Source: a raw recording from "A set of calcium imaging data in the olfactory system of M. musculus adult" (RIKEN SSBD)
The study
In vivo two-photon GCaMP imaging (Olympus FV1000) of olfactory sensory neurons (OSNs) and mitral/tufted cells. The collection was made to compare activity during nasal airflow (natural breathing, artificial sniffing or continuous flow) and during odors at several dilutions.

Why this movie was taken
It is one trial of many in a series on mechanosensory (airflow) responses, not chosen for what it shows. It films OSN cell bodies in the olfactory epithelium; the site and the use of an unnamed odor are inferred from a folder name. GCaMP (variant not recorded) brightens when calcium rises. Artificial sniffing is inferred at one cycle per 0.6 s. Stimulus times are not recorded; odor onset is only inferred, at about 49 s. Both panels show the same 509 x 24 µm strip, 0.66 µm per pixel. Top: fluorescence (gray), lightly smoothed. Bottom: dF/F against the mean of 42-47 s, blurred: black no change, red +18%, yellow +48%, white +90% or more, blue -15%, cyan -30%. There are 282 frames, 0.106 s apart, each the mean of 3 scans, from 30.0 to 59.8 s of a 60 s recording. No motion or bleaching correction; airflow may move the tissue.

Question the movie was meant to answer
Does calcium in OSN cell bodies change during artificial sniffing or the probable odor period, and if so, where and when?

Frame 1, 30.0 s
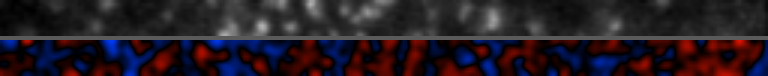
The strip holds the cell bodies of olfactory sensory neurons, each a bipolar cell with a ciliated dendrite facing the nasal air and an axon running to the olfactory bulb. In the cilia, an odorant receptor works through Golf and adenylyl cyclase III to raise cAMP and open cyclic nucleotide-gated channels. Calcium enters, calcium-activated chloride channels add depolarization, and the resulting spikes probably supply much of the calcium that GCaMP reports in the soma. Work elsewhere shows that some of these neurons also respond to air pressure, apparently through the same cAMP cascade. This trial asks whether artificial sniffs alone move somatic calcium, and whether a probable odor at about 49 s adds to it. Each neuron normally expresses one receptor type, so an odor should recruit only some cells.

At present the neurons show no clear activation. Scattered round somata, densest mid-strip, stand out from dim neighbours, but brightness alone could reflect GCaMP expression, focus or resting calcium. Relative to 42-47 s, the strip is a patchwork of small rises and falls, none strong or clearly soma-shaped, which fits noise or slight tissue shift. One end lies mostly slightly above that later reference, perhaps through drift or bleaching. A single frame cannot reveal sniff-locked rhythm.

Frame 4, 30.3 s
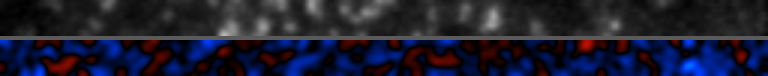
The sensory neurons still show no clear calcium response. The brighter somata keep their places and nearly their brightness, and no rise is shaped like a cell body and persists. Instead, fluorescence sags slightly across much of the strip, most at the dim end that began above the reference: it stays high for about 0.1 s, turns patchy, then drops below reference by 30.3 s.

That reversal weakens my earlier suggestion of drift or bleaching, which would act over many seconds. Calcium clearance is also an unlikely cause, because pumps, exchangers and the indicator's own unbinding usually make somatic GCaMP signals fall over several hundred milliseconds or longer, and the drop spans a region without distinct somata. A small focus shift as air moves the epithelium is more likely, with photon noise exaggerating dF/F in dim tissue. The interval covers half of an inferred 0.6 s sniff, but one swing cannot show sniff-locking.

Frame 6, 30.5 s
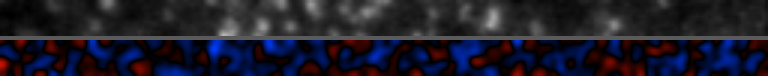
The sensory neurons still show no calcium response. The shallow sag deepens at 30.4 s to cover most of the strip, then by 30.5 s gives way to a patchwork of small rises and falls. The dip spares no particular group of cells and is plain in dim tissue between somata, so a shared cause such as focus moving as air displaces the epithelium remains likelier than many neurons lowering their calcium together.

One of the brightest somata briefly rises above its reference at 30.4 s, with a fall beside it, and has lost that rise a frame later. A true calcium transient in a soma should fade over several frames as the cell clears calcium and GCaMP releases it, so this blip is probably displacement or noise. The fall and recovery over about half a second would suit one inferred sniff, but a single swing cannot establish rhythm, and it would more likely report tissue movement than mechanosensory firing.

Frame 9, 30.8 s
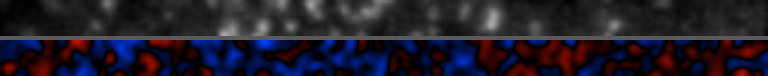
The sensory neurons remain without a clear calcium response. The brighter somata keep their places and nearly their brightness, while small rises and falls reshuffle within a tenth of a second. One small, dim soma brightens at 30.6 s but loses the gain by the next frame. As with the earlier blip, that is too brief for a typical somatic GCaMP transient, so noise or slight displacement is the likelier cause.

Mid-strip, slight gains at 30.6 s give way to mostly slight losses by 30.8 s, while a stretch toward one end sits slightly above reference. Both cross dim tissue as well as somata, so they give no sign of a receptor-defined subset being recruited. Uneven tissue movement could explain them.

The record now exceeds one inferred sniff, without a distinct repeat of the early fall. Weak mechanosensory input could still be hidden: somatic GCaMP may smooth sniff-by-sniff spiking, and a steady response present throughout the reference would cancel out of dF/F.

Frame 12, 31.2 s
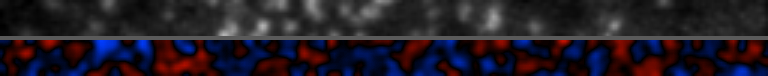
The sensory neurons still show no clear calcium response, but the tissue now repeats its shallow, widespread dip. Fluorescence falls below reference across most of the strip at 31.0 s, stays low at 31.1 s, and returns to a patchwork of small rises and falls by 31.2 s. This revises my last note, which found no distinct repeat: the two dips are roughly 0.6 s apart, close to one inferred sniff, although a single interval cannot establish rhythm.

The dip again crosses dim tissue as well as somata, and it reverses within about 0.1 s. Calcium would have to fall and recover in step across many neurons, faster than somatic GCaMP usually follows. Airflow rocking the epithelium through focus is therefore likelier. At 31.0 s the brightest soma gains along one side while its surroundings lose signal, and the gain shrinks within a frame, which suits slight displacement better than mechanosensory firing.

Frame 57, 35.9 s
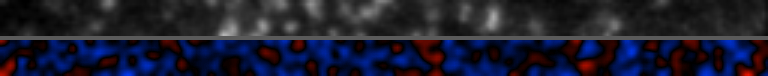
The sensory neurons have kept much the same resting calcium for nearly five seconds of inferred sniffing. The same somata stand out at nearly the same brightness, and none has climbed steadily above its reference, so repeated sniffs have not produced a visible build-up of somatic calcium.

What does recur is the shallow, tissue-wide dip. Fluorescence sits below reference across most of the strip from 35.1 to 35.3 s, recovers patchily by 35.5 s, and sinks again by 35.8 s. This second pair of dips, again about 0.6-0.7 s apart, strengthens the case for a sniff-paced rhythm.

During both dips, tissue beside one bright soma gains signal while its surroundings lose it, and the gain largely disappears between them. A mechanosensitive neuron could in principle do this, but the signal comes and goes quickly beside the soma, so airflow more probably shifts a neighbouring cell into the focal plane. Small sniff-locked calcium changes could still be hidden beneath this movement.

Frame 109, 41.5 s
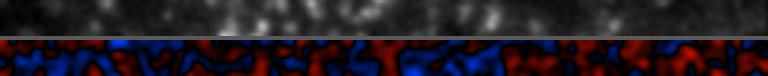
The sensory neurons have held a nearly steady resting calcium level through several more seconds of inferred sniffing. The same somata stand out at much the same brightness, and none shows a sustained, soma-shaped rise, so continued airflow has neither visibly built calcium up nor run it down.

The tissue still dips at close to the sniff interval, with losses most evident at 40.6 and 41.1 s and returns between them. These dips look shallower and patchier than those near 35 s, and gains and losses are now more evenly balanced. That could reflect slow settling of the tissue toward the plane it occupies during the 42-47 s reference; fading mechanosensory input is less likely, because the swing is clearest in dim tissue with few distinct somata.

The neurons therefore approach the probable odor period from a quiet, stable baseline, although a constant airflow response would be hidden in it.

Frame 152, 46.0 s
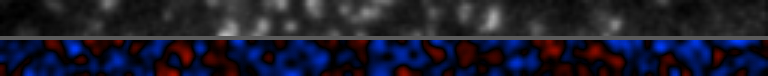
The sensory neurons are still at rest just before the probable odor period. In raw fluorescence the same somata stand out at much the same brightness as at 41.5 s, with no new cell recruited. That comparison matters because these frames lie inside the 42-47 s reference, where dF/F averages to zero by construction and would hide a steady airflow response.

The sniff-paced swing persists: most of the strip sits slightly above reference around 45.0-45.2 s, below it at 45.3-45.5 s, above again at 45.6-45.7 s, then below by 46.0 s. My suggestion that it was fading as the tissue settled now looks weak; gains and losses balance partly because the reference averages over both.

One bright soma's edge loses signal at 45.6-45.7 s while its surroundings gain, then recovers by 45.9 s. This opposite phase favours rocking tissue over shared mechanosensory calcium entry, though small responses could hide beneath it.

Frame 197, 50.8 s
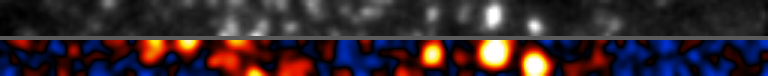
A small subset of the sensory neurons now holds strongly raised calcium, the first sustained, soma-shaped response in this trial. It starts at about 48.7-48.9 s in three separate somata and one at the strip's edge, and involves a second edge soma and a weaker, diffuse group from about 49.2 s. By 50.8 s two of the separate somata exceed +90%, including one barely visible at 46.0 s. Many other somata, including bright mid-strip ones, stay near baseline.

The rise lasts about two seconds while the surrounding tissue keeps swinging at the sniff interval, so rocking cannot explain it. Selective recruitment during unchanged sniffing fits the probable odor binding receptors that only some cells express, with cAMP signalling driving spikes and calcium entry.

All three separate somata are still gaining at 50.8 s. Since 49.6 s the once-dim one has nearly doubled its gain, while the brightest and the weakest have added about a third. Entry therefore still exceeds clearance, perhaps with different receptor sensitivities. The once-dim cell, which barely rocks, climbs smoothly through several sniffs without steps, probably because slow somatic GCaMP merges them. The brightest cell's ripple runs opposite to the tissue, as it did before the response, and so looks like movement.

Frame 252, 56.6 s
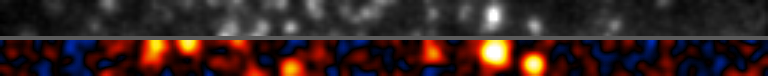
Most responding neurons have passed their calcium peak and are now falling at unequal rates. The three separate somata, one edge soma and most of the diffuse group crest at about 51-52 s; the other edge soma stays high until about 53-54 s. By 56.6 s the brightest soma's outer neighbour, which rose most, has lost nearly 60% of its peak gain, the weakest of the three about half, much of the diffuse group about half, and the edge somata roughly a quarter to a third. The brightest has lost only about a tenth, although its signal reaches the display ceiling, so that fall is a minimum.

One soma beside the diffuse group is a slow riser rather than a late recruit. Already above baseline at 50.8 s, it nears +40-45% in raw fluorescence by about 52-53 s and about +50% at 54-56 s. Its sniff ripple runs in phase with the tissue, as before the response, so the ripple is probably rocking and the sustained gain calcium.

A nearly shared crest suggests a common cause, such as odor weakening or ending, but offset is not recorded. Adaptation, in which calcium-calmodulin inhibits the cyclic nucleotide-gated channels [PMC7198493], could contribute. The unequal decay suggests that receptor affinity or calcium clearance also differs, and the slow riser may have a less sensitive receptor or slower odor access.

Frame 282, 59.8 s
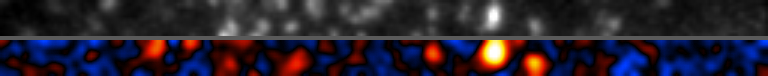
The responding neurons are clearing calcium slowly and unequally, and none of the main responders has returned to baseline by the end. Averaged over whole sniffs, the brightest soma's outer neighbour loses a further two-fifths of its remaining gain, and the weakest of the original three and one edge soma lose about a third; the other edge soma falls more gently. The brightest also declines, by roughly a sixth, but remains near +80% in dF/F. Parts of the diffuse group are close to baseline, whereas the slow riser keeps nearly all its gain.

The whole tissue is in a dip at 59.8 s, which exaggerates the final weakness of the edge somata and slow riser. Their ripple follows the tissue, while the brightest soma swings oppositely, strongest in the dips, as before the odor period. Rocking therefore still explains the ripple better than sniff-locked calcium entry, but not the decline that remains once whole sniffs are averaged.

Lingering odor, continued delivery or slow clearance could each sustain calcium. Sniffing alone produced no distinguishable somatic response, although a small or constant one could remain hidden; during the probable odor period a small subset of cells held raised calcium for about eleven seconds, until the recording ended.

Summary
Each olfactory sensory neuron normally expresses one receptor type. Odor binding raises cAMP in the cilia, opening cyclic nucleotide-gated channels. The resulting current drives spikes, which probably supply much of the somatic calcium that GCaMP reports.

From 30.0 to about 48.5 s, inferred sniffing produced no sustained, soma-shaped rise. The whole tissue swung shallowly every 0.60 s, including dim areas between somata. Clearly swinging somata brightened either with the tissue or exactly opposite to it, without the lag expected of slow somatic calcium, which suits rocking through focus better than shared calcium entry.

At about 48.7-48.9 s calcium rose in three separate somata and one edge soma, followed from about 49.2 s by a second edge soma and a weak, diffuse group. Most crested at about 51-52 s. They then diverged: the brightest cell's outer neighbour kept only about a quarter of its peak gain by 59.8 s, the weakest of the three about a third, and the brightest at least three quarters. One soma rose slowly, levelled off near 54-56 s and barely declined. All the main responders remained raised at the end.

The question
The movie answers this partly. Calcium clearly rises from about 48.7 s in a small subset of somata while many others stay near baseline. In three companion trials of the same strip, the same cells rise within about 0.1-0.4 s of the same time, which argues for a timed stimulus rather than spontaneous activity. The onset agrees with the inferred odor time, but that time is approximate, and without a blank trial odor is not proven.

For sniffing, there is no distinguishable somatic response from 30.0 to 48.5 s. Tissue movement could mask small sniff-locked changes, and a constant response would cancel in dF/F. A comparison without airflow is needed.

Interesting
1. The responding somata follow different time courses, and the main contrasts recur in the companion trials: the outer neighbour always falls fast, the brightest falls slowly and one soma rises slowly. I am confident these are properties of the cells, unsure of their cause. Receptor sensitivity, adaptation, odor access or clearance could differ; display and GCaMP ceilings may flatten the brightest. Waveform and latency also vary between cells elsewhere [PMC9354957]. Several dilutions with recorded odor timing would test this.

2. Resting brightness does not predict responsiveness: one strong responder was barely visible at 46.0 s, while bright mid-strip somata stayed near baseline. This suits receptor identity setting recruitment. I am confident of the pattern, less of its meaning, because dim baselines inflate dF/F. An odor panel, followed by a strong general activator such as forskolin, would separate unresponsive from unmatched cells.

3. The outer neighbour, which barely rocks, climbs smoothly for about 2.5 s, through four sniffs, without steps. Merged sniff responses or lingering odor could explain this; I am moderately sure. Merging is not inevitable, since some somata in awake mice follow single breaths [PMC9354957]. Varying sniff rate and odor duration, with a faster indicator and motion correction, would distinguish them.

